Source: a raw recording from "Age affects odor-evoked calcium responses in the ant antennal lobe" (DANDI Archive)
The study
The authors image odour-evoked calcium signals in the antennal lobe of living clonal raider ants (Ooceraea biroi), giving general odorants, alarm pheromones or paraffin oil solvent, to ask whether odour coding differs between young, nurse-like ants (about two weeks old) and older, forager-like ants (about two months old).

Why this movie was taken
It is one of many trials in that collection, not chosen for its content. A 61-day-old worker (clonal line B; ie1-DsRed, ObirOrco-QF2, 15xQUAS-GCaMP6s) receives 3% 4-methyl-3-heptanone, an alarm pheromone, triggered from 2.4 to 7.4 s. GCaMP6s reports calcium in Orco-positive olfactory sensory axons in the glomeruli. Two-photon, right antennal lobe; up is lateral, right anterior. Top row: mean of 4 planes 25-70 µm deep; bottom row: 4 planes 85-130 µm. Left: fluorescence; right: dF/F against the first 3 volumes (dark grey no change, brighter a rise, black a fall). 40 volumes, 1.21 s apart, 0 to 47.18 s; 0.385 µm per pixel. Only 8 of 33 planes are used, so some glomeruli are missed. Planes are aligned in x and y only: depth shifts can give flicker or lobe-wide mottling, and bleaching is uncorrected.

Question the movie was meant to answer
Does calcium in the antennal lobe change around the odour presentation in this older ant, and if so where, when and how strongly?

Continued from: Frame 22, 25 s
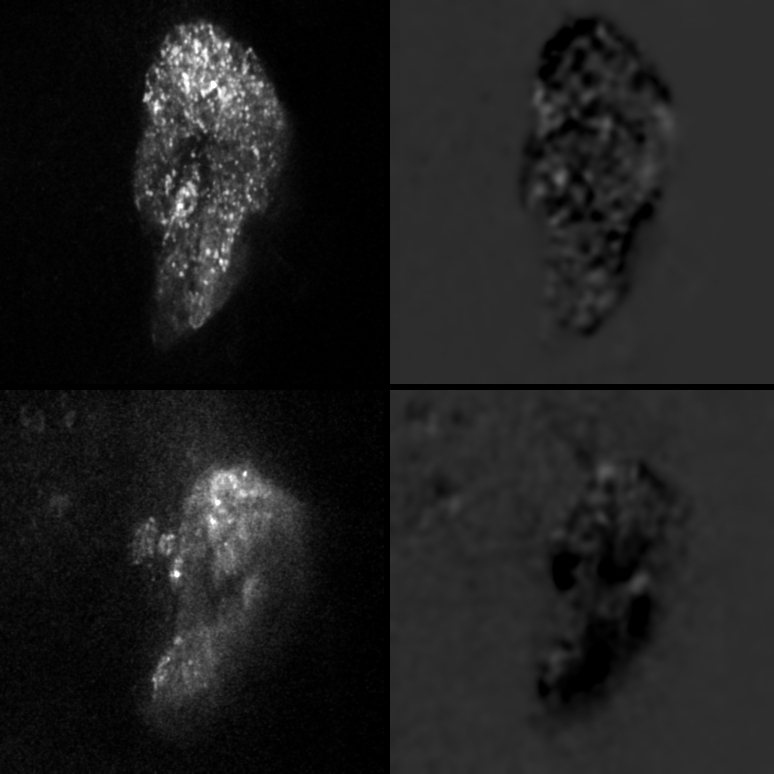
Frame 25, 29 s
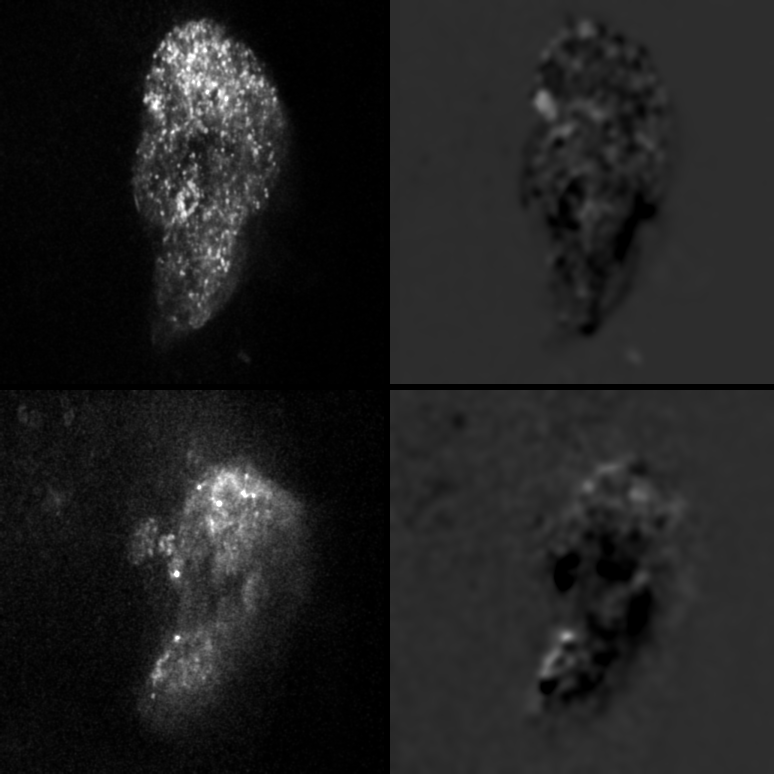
The posterior glomerulus did not clear at 25 s. Its compact dF/F patch is back in the same place by 27 s, dips at 28 s and stands at about +35% at 29 s, almost 22 s after the odour command ended, with clustered bright terminals in raw fluorescence. Its return as the surrounding lateral mottling flattens fits tissue tilting back into place. This is roughly half its height at 7 s, so its axons probably still hold raised calcium but are slowly losing it. Lingering vapour or prolonged firing could stretch the decay this far; a lasting positional offset could also contribute.

The deep medial lobule regains signal along its posterior-lateral side, where one punctum appears at 27 s and brightens by 29 s. The lateral cap gains a patch and a rim over the same volumes. Since the superficial anterior-medial loss deepens and a faint spot reappears beyond the medial tip, renewed displacement explains these gains better than late recruitment of axons.

The deep anterior focus is weaker than before, at about +14% at 27 s and +11% at 28 s, and fades at 29 s, while the two compact losses stay fixed. Calcium may be falling there, though drift could do the same.

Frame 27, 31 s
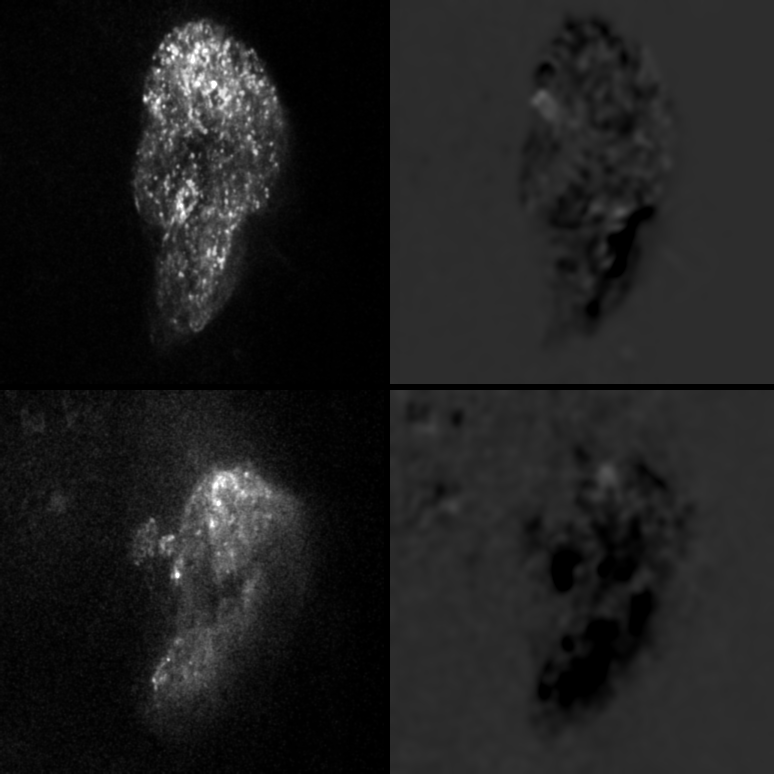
The lobe has probably slipped in depth again, so the drop at 31 s says little about calcium. At 30 s the posterior glomerulus is still bright, almost 23 s after the odour command ended. At 31 s it dims and stretches, with a dark spot just lateral to it, while bright deep puncta vanish and paired gains and losses appear around profiles outside the lobe. The dips at 18, 24-25 and now 31 s share features, and the deep fluorescence now matches 25 s most closely. Repeated movement, perhaps from muscle contraction or haemolymph pumping, is a better explanation than repeated calcium changes.

The deep medial lobule loses its posterior-lateral gain over two volumes and falls almost entirely below baseline, as the lateral cap's gains also mostly disappear. This supports the view that those gains were not late axon recruitment.

The deep anterior focus reappears as a streak at 30 s, then nearly vanishes with the shift, so its own decline cannot be timed here. The two compact losses hold their places.

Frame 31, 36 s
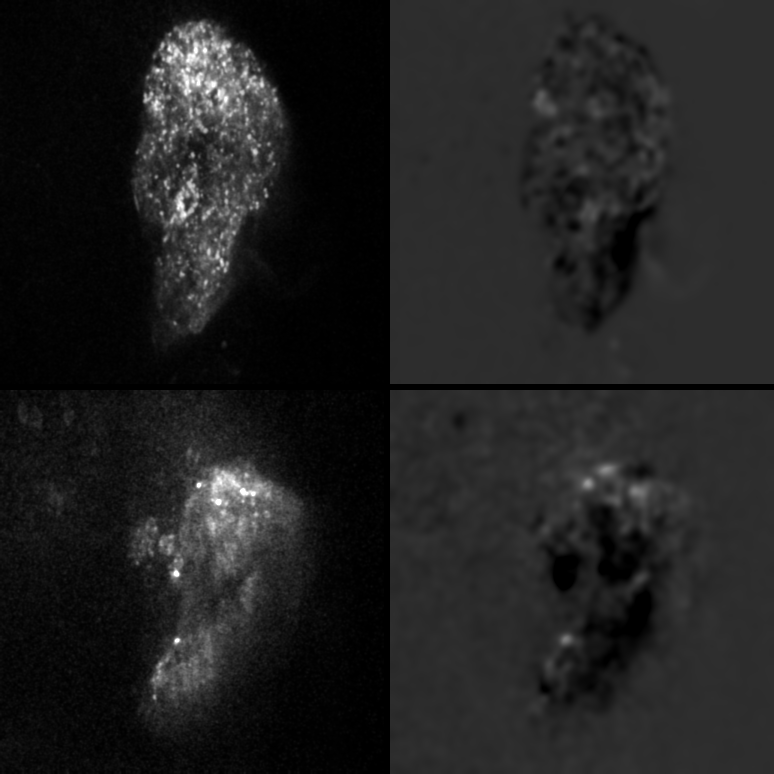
The lobe jerked again around 33 s and then eased back over about 3.6 s, and the posterior glomerulus returned with it. Widespread superficial losses at 33 s erased its dF/F patch; they lightened by 34 s, and a compact patch re-emerged at 35-36 s in the same place. Its axons may still hold raised calcium almost 29 s after the odour command ended, but it is weaker than at 29 s, and a lasting offset could contribute.

In the deep planes, the lateral cap gains several compact spots that build from 34 s, matched by sharp bright puncta in raw fluorescence. The medial lobule regains its posterior-lateral side and its punctum, as at 27-29 s. Repetition of that pattern, alongside fading profiles outside the lobe, fits terminals re-entering the planes better than late odour recruitment.

The deep anterior focus is only a faint streak between losses, so it remains provisional. The two compact losses and the superficial anterior-medial loss persist, suggesting incomplete realignment.

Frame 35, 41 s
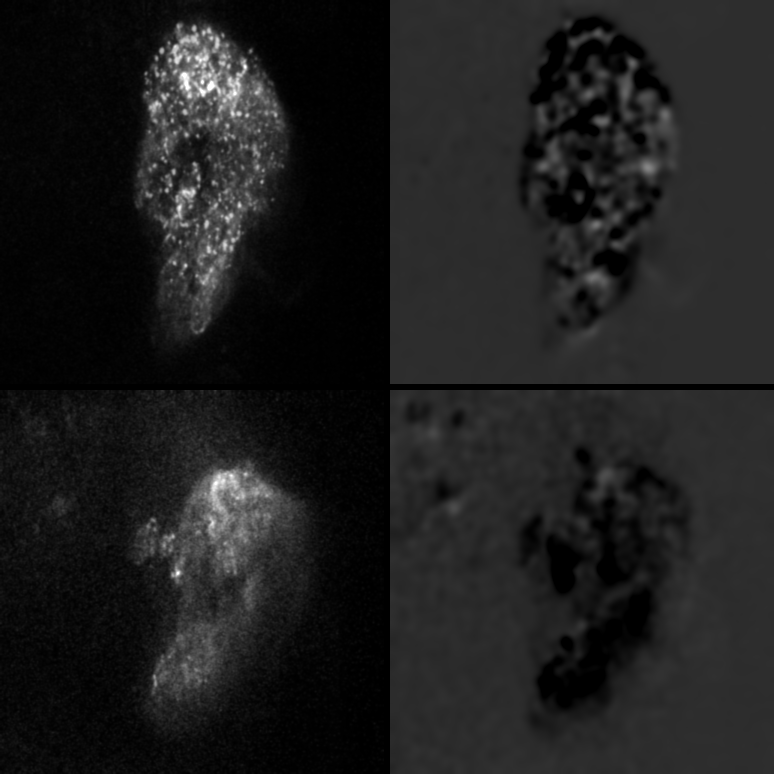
The posterior glomerulus's axons probably still held raised calcium at 40 s, more than 32 s after the odour command ended: the compact patch stayed in place from 36 to 40 s while its neighbours changed little. It vanishes at 41 s because the lobe jerks again, so the loss cannot be read as clearance. Losses ring the superficial lateral margin, its puncta rearrange, and the long-standing anterior-medial loss breaks up and partly fills in. Opposite changes at the two ends resemble 25 s and fit a tilt better than inhibition of the terminals.

The deep planes begin shifting one volume earlier. Bright puncta in the lateral cap and medial lobule fade at 40 s and are mostly gone at 41 s, when the lobule falls below baseline and profiles outside the lobe change. This supports displacement behind those earlier gains. The two compact losses persist; the deep anterior focus is barely visible and remains provisional.

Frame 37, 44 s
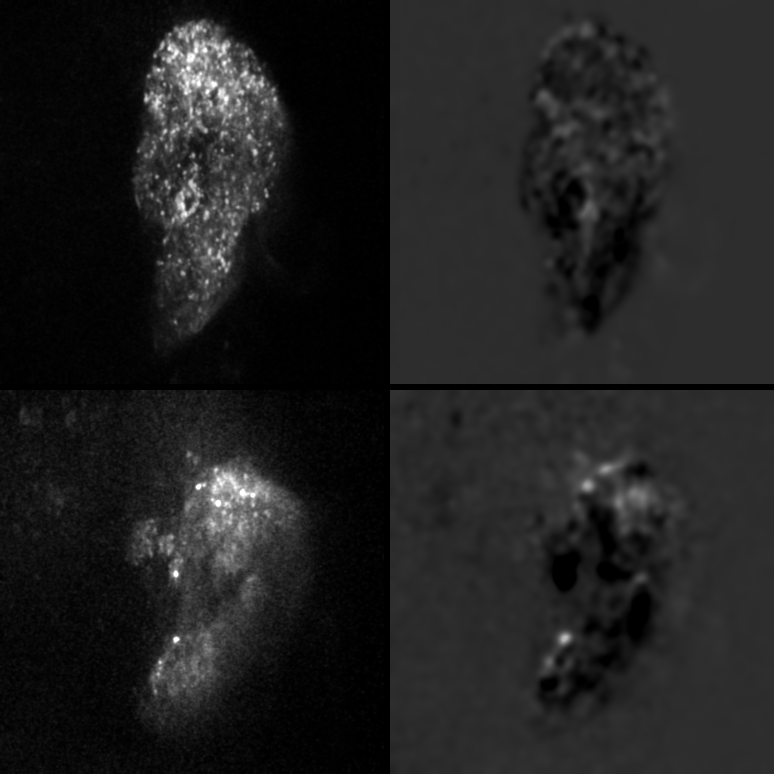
The lobe is easing back from the 41 s jerk, and the posterior glomerulus returns only weakly, about 36 s after the odour command ended. Superficial losses lift by 42 s, and at 44 s a faint compact patch stands at its usual place on the posterior edge. Its axons may still hold some calcium, but the signal is much weaker than at 29 s. Bleaching is a poor explanation, because the superficial fluorescence as a whole is about as bright as it was then. Gradual clearance or incomplete realignment could each explain the drop.

The deep planes recover about one volume later. The medial lobule is still well below baseline at 42 s, then its punctum and those of the lateral cap reappear sharply at 44 s, repeating the 33-36 s sequence without a new odour command. Terminals re-entering the planes explain this better than renewed firing.

A superficial streak brightens beside a dark patch near the base of the medial lobe, as the anterior-medial loss returns; this pairing also suggests displacement. The two compact deep losses persist, and the deep anterior focus is only a faint streak.

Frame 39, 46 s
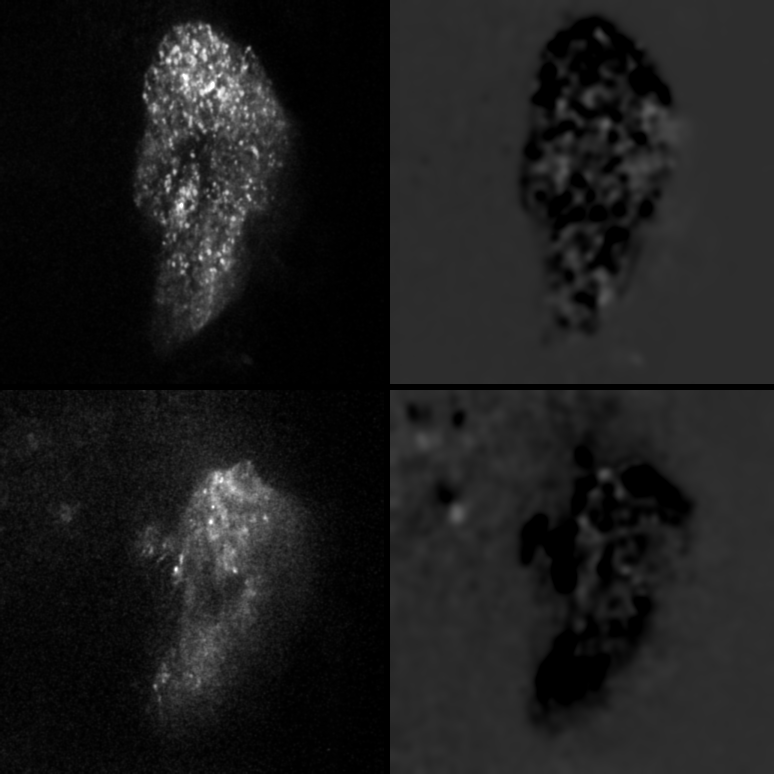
The lobe jerks again at 46 s after a brief settling, so the posterior glomerulus cannot be followed to the end of its response. At 45 s its compact patch was slightly clearer than at 44 s against flatter lateral neuropil. Its axons may therefore still have held some calcium about 37 s after the odour command ended, although a lasting offset remains possible.

At 46 s losses ring the superficial lateral margin and swallow the patch, while the anterior-medial loss breaks up. In the deep planes, bright puncta vanish from the lateral cap and medial lobule, the lobule and posterior cluster thin in raw fluorescence, and profiles outside the lobe show paired gain and loss. Inhibition of the terminals would not move those profiles, so displacement explains this best.

The lobe now sits much as it did in the 8 s jerk, which allows a fairer comparison. Then the deep anterior focus stood about 30% above baseline; now it is slightly below. Posture alone therefore does not explain its earlier brightness, and calcium that has since cleared is the likelier reading, with some dimming from drift or bleaching.

The compact loss posterior to the focus fragments with the jerk, which favours an offset over sustained inhibition there.

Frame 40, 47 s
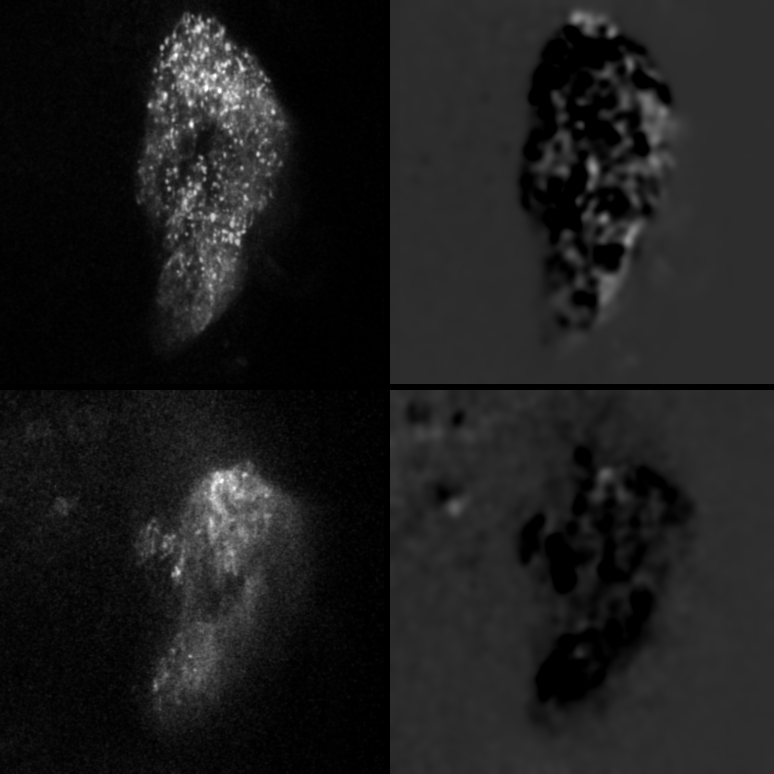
The lobe has slid or tilted further, so the recording ends with the superficial sensory axons' calcium unreadable. Superficial dF/F now gains along the anterior margin and at the lateral tip and loses along much of the posterior side, as the raw outline extends laterally and its central dark gap widens. This resembles the 8-10 s sequence without matching it exactly, now almost 40 s after the odour command ended, so the movement needs no odour trigger. At 10 s a bright group stood near the posterior glomerulus; none is clear now, which could reflect calcium decline, bleaching or a different offset.

In the deep planes, the medial lobule and posterior cluster partly refill and the anterior-lateral loss eases, again favouring displacement over inhibition.

Overall, this old ant's best-supported response is one superficial posterior glomerulus, rising by 5 s, reaching about +65% at 7 s and apparently outlasting the odour. The deep anterior focus, rising at 6 s, is a probable second response. Their true durations are uncertain because of movement, and this trial alone cannot test whether either is specific to the pheromone.

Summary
Orco-positive sensory neurons sharing a receptor send their axons to one glomerulus, where spikes admit calcium and drive transmitter release, so an odour's identity is carried by which glomeruli respond. Before the trigger, no glomerulus stood out. During the alarm pheromone, one small superficial glomerulus at the posterior edge rose by 5 s, about 2.4 s after the trigger, and reached about +65% at 7 s. It outlasted the odour command, reappearing in one place until about 45 s, progressively weaker.

A deep anterior focus appeared at 6 s (about +44%), while the odour was still on. It stayed bright to about 23 s with dips, then faded to a streak. Most of the lobe showed no response separable from movement. The lobe shifted repeatedly, most strongly at 8-10, 25, 33, 41 and 46-47 s, making terminals enter and leave the imaged planes. Widespread losses therefore mostly reflect displacement rather than inhibition, although bleaching or lowered firing may contribute to lasting deep losses.

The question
Yes, at two sites. Calcium most likely rises in one superficial posterior glomerulus: about +18% at 5 s and +65% at 7 s, against surroundings near baseline. In steadier volumes it then reads about +30 to +50% at 13-23 s, +35% at 29-30 s, +20% at 36-39 s and about +13% at 45 s. Superficial fluorescence as a whole falls only some 8% in those steadier volumes, so bleaching does not explain the decline. The deep anterior focus is a probable second response, about +30 to +50% at 6-17 s. Its dark neighbour is exaggerated by the last reference volume, when that margin was displaced and bright.

Posture alone explains the deep focus poorly: the lobe sits alike at 8 and 46 s, yet the focus is about +30% at 8 s and below baseline at 46 s. Another pheromone trial of this ant shows both sites rising by 5 s in the same places and lasting beyond 40 s. In its propionic acid trial the posterior site does not rise, and the deep site shows only a weaker, unsteady gain of up to about 25% amid broader gains. An old ant given the same pheromone, and a young ant given solvent, showed no comparable superficial spot. No solvent trial of this ant was compared, and 8 of 33 planes cannot give total glomeruli recruited or an age effect.

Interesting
1. The posterior glomerulus seems to outlast the odour command by over 30 s while slowly declining. Lingering vapour, prolonged receptor firing or slow calcium removal could sustain it; repetition in a second trial makes a pure positional offset unlikely. I am fairly confident that it outlasts the odour, but not of its full duration. Measuring vapour with a photoionisation detector, recording antennal spikes and adding solvent trials would separate these.

2. The deep focus fades earlier than the posterior glomerulus here, but in the other pheromone trial of this ant it stays raised past 40 s. Faster decay is therefore not a stable property of these axons; drift in this trial, or adaptation that differs between exposures, could explain it. Its weak gain in the propionic acid trial could mean broader tuning or just movement. Confidence is low. Concentration series with three-dimensional registration and a calcium-independent axonal marker would test this.

3. The lobe returns repeatedly to similar displaced positions (8 and 46 s; 11 and 33 s; more loosely 10 and 47 s), perhaps through muscle contraction or haemolymph pumping. Recurrent movement is well supported; its cause is a guess. Filming the head and abdomen during imaging, with and without odour, would test it.

